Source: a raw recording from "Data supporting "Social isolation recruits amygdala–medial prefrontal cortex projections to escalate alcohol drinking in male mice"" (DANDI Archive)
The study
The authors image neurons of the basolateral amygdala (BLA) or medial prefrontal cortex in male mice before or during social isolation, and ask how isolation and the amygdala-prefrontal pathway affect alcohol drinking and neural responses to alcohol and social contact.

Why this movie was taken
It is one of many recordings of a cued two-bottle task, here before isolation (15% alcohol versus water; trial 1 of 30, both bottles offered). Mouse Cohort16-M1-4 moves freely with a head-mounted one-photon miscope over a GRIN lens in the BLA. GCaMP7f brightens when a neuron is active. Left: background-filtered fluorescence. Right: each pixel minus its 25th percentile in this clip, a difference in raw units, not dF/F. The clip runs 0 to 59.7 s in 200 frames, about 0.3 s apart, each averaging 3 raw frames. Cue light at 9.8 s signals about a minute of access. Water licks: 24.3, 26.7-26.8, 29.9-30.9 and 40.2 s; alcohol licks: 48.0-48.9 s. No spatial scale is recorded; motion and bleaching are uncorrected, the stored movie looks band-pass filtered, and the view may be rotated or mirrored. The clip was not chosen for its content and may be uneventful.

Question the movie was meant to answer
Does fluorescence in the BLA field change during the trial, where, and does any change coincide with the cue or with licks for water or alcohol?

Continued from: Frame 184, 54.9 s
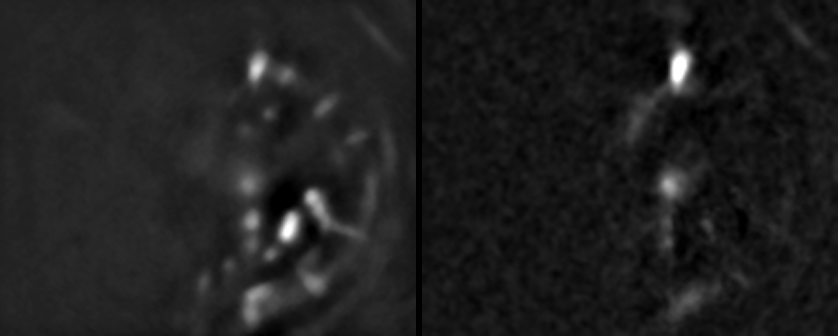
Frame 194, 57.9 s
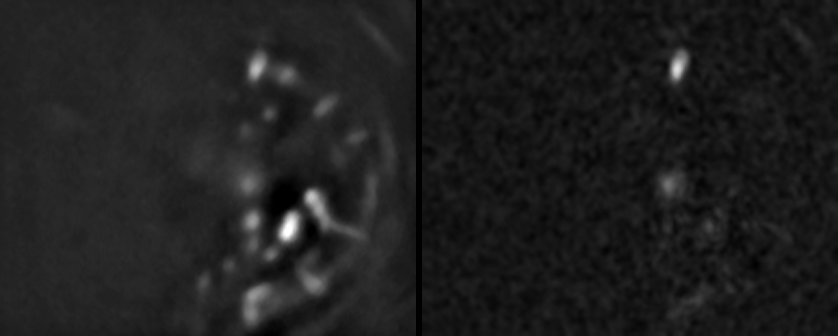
The upper neuron and the soft-edged third neuron are both clearing calcium after their shared rise, with no convincing new burst. The upper cell's excess narrows and dims steadily but still fills its core at 57.9 s. The third cell loses its signal more slowly at first, then fades to a weak, rounded patch. Clearance this slow suggests a large calcium load or some trailing spikes.

The curved process beside the upper neuron fades faster and is essentially lost by 57.0 s. Thin dendrites can clear calcium faster than somata, so this still fits a dendrite of that cell. From 55.5 s its remnant looks like a separate, diffuse patch, so an out-of-focus neighbour remains possible; it is not the blurred neuron seen near 18-19 s, which lies elsewhere and stays quiet.

The brightest body's spot appears at 55.5 s, vanishes at 55.8 s and returns by 56.4 s, which fits tissue movement. The long band's patch fades gradually to a trace, as clearing calcium would. No field-wide recruitment follows the paired rise.

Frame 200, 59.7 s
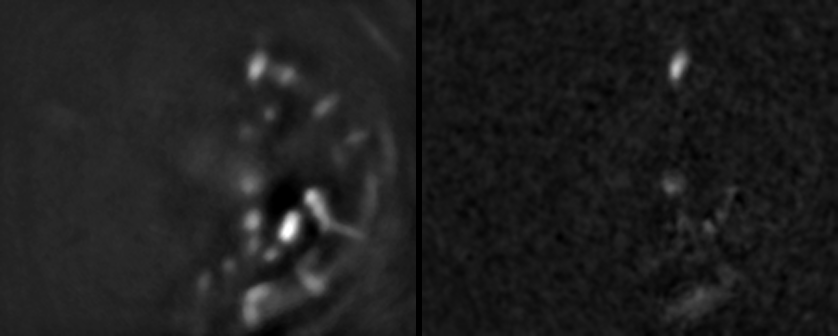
The long band probably contains weakly active cells or processes as the clip ends. Its patch grows from a trace at 57.9 s to a broad streak by 58.5-58.8 s and persists, slightly weaker, at 59.7 s. Meanwhile the bright edges move to the opposite side of the column of small bodies and onto the elongated neuron, so the tissue likely shifts back under the lens. The band's signal survives that reversal, which favours calcium over sideways movement, though focus drift remains possible.

The upper neuron keeps clearing calcium until about 59.1 s; its slight recovery by 59.7 s is too small to call a burst. The soft-edged third neuron fades slowly without new firing.

Over this trial, a few neurons fire intermittently, sometimes two together. Most bursts near drinking resemble others without it. Only the elongated neuron's spot was raised mainly around the water licks, starting with the first, and a single trial cannot show whether that is a response. No cue or alcohol response is clear.

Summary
The basolateral amygdala's principal neurons are kept sparsely active by local inhibition; GCaMP7f reports their spiking as a fast calcium rise and slower decay. Here a few cells fire intermittently while most labelled bodies show no convincing transient. The upper neuron is active at 0 s and bursts near 8, 11.5, 15.5, 23.7 and 31 s. It then falls quiet from about 32 s, apart from a small burst at 45 s, stays low through alcohol licking and resumes at 54-55 s. The soft-edged third neuron, dark early because it was near rest, fires small bursts near 3, 7.5, 13.5 and 15.9 s and larger ones from 20 s on (near 24, 32, 47, 51.3 and 54.9 s). A cell near the rim (8.7 s) and a blurred cell (18-19 s) fire once each. A spot in the elongated neuron switches on at 24.6 s and fades by about 37 s. The long band probably holds active cells or processes, rising near 40-42, 47-48 and 58-59 s. Abrupt, shared edge changes (6.9, 35-36, 50.4-50.7 s) are best explained by tissue shifts of a tiny fraction of a soma's width.

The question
Partly. Fluorescence clearly changes, mainly in the upper and third neurons, the elongated neuron's spot and the long band. No cell is clearly recruited by the cue: the long band's small rise begins at 9.3 s, before it, and the upper neuron's rise from 11.4 s resembles its pre-cue bursts. For water, the elongated neuron's spot jumps within about 0.6 s of the first lick (24.3 s) and stays raised through the 29.9-30.9 s bout, but not at the 40.2 s lick. The upper and third neurons rise about 0.6 s before that first lick; in the later bout the upper cell fires at 30.9 s and the third just after licking ends. The long band starts rising in the frame of the 40.2 s lick. For alcohol, the third cell and the band rise about a second before the first lick, and the third cell again about two seconds after the last, while the upper cell is already quiet. One trial cannot establish a response to cue, water or alcohol.

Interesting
1. The elongated neuron's spot is at baseline for 24 s, then raised mainly around the water licks and not during alcohol. It may signal water contact, licking or being at that spout. I am confident that the step is not tissue movement, but with a single onset the match to licking could be chance. Aligning its trace to water, alcohol and dry-spout licks across all 30 trials would test it.

2. The upper and third neurons jump together near 15.9, 23.7-24.0 and 54.6-54.9 s, more often than shifting one trace in time would usually give, although each also fires alone. The 23.7 s pair comes just before the first lick, so shared drive by approach or arousal is possible. Confidence is low to moderate; event correlations across trials, with video and head acceleration, would test it.

3. The upper neuron switches from repeated bursting to a long, reversible quiet spell (about 32-54 s, with one small burst). This could reflect inhibition, reduced drive or a behavioural state. I am confident of the low signal, but not of its cause. Motion-corrected traces across trials, with video and then interneuron manipulation, could test it.

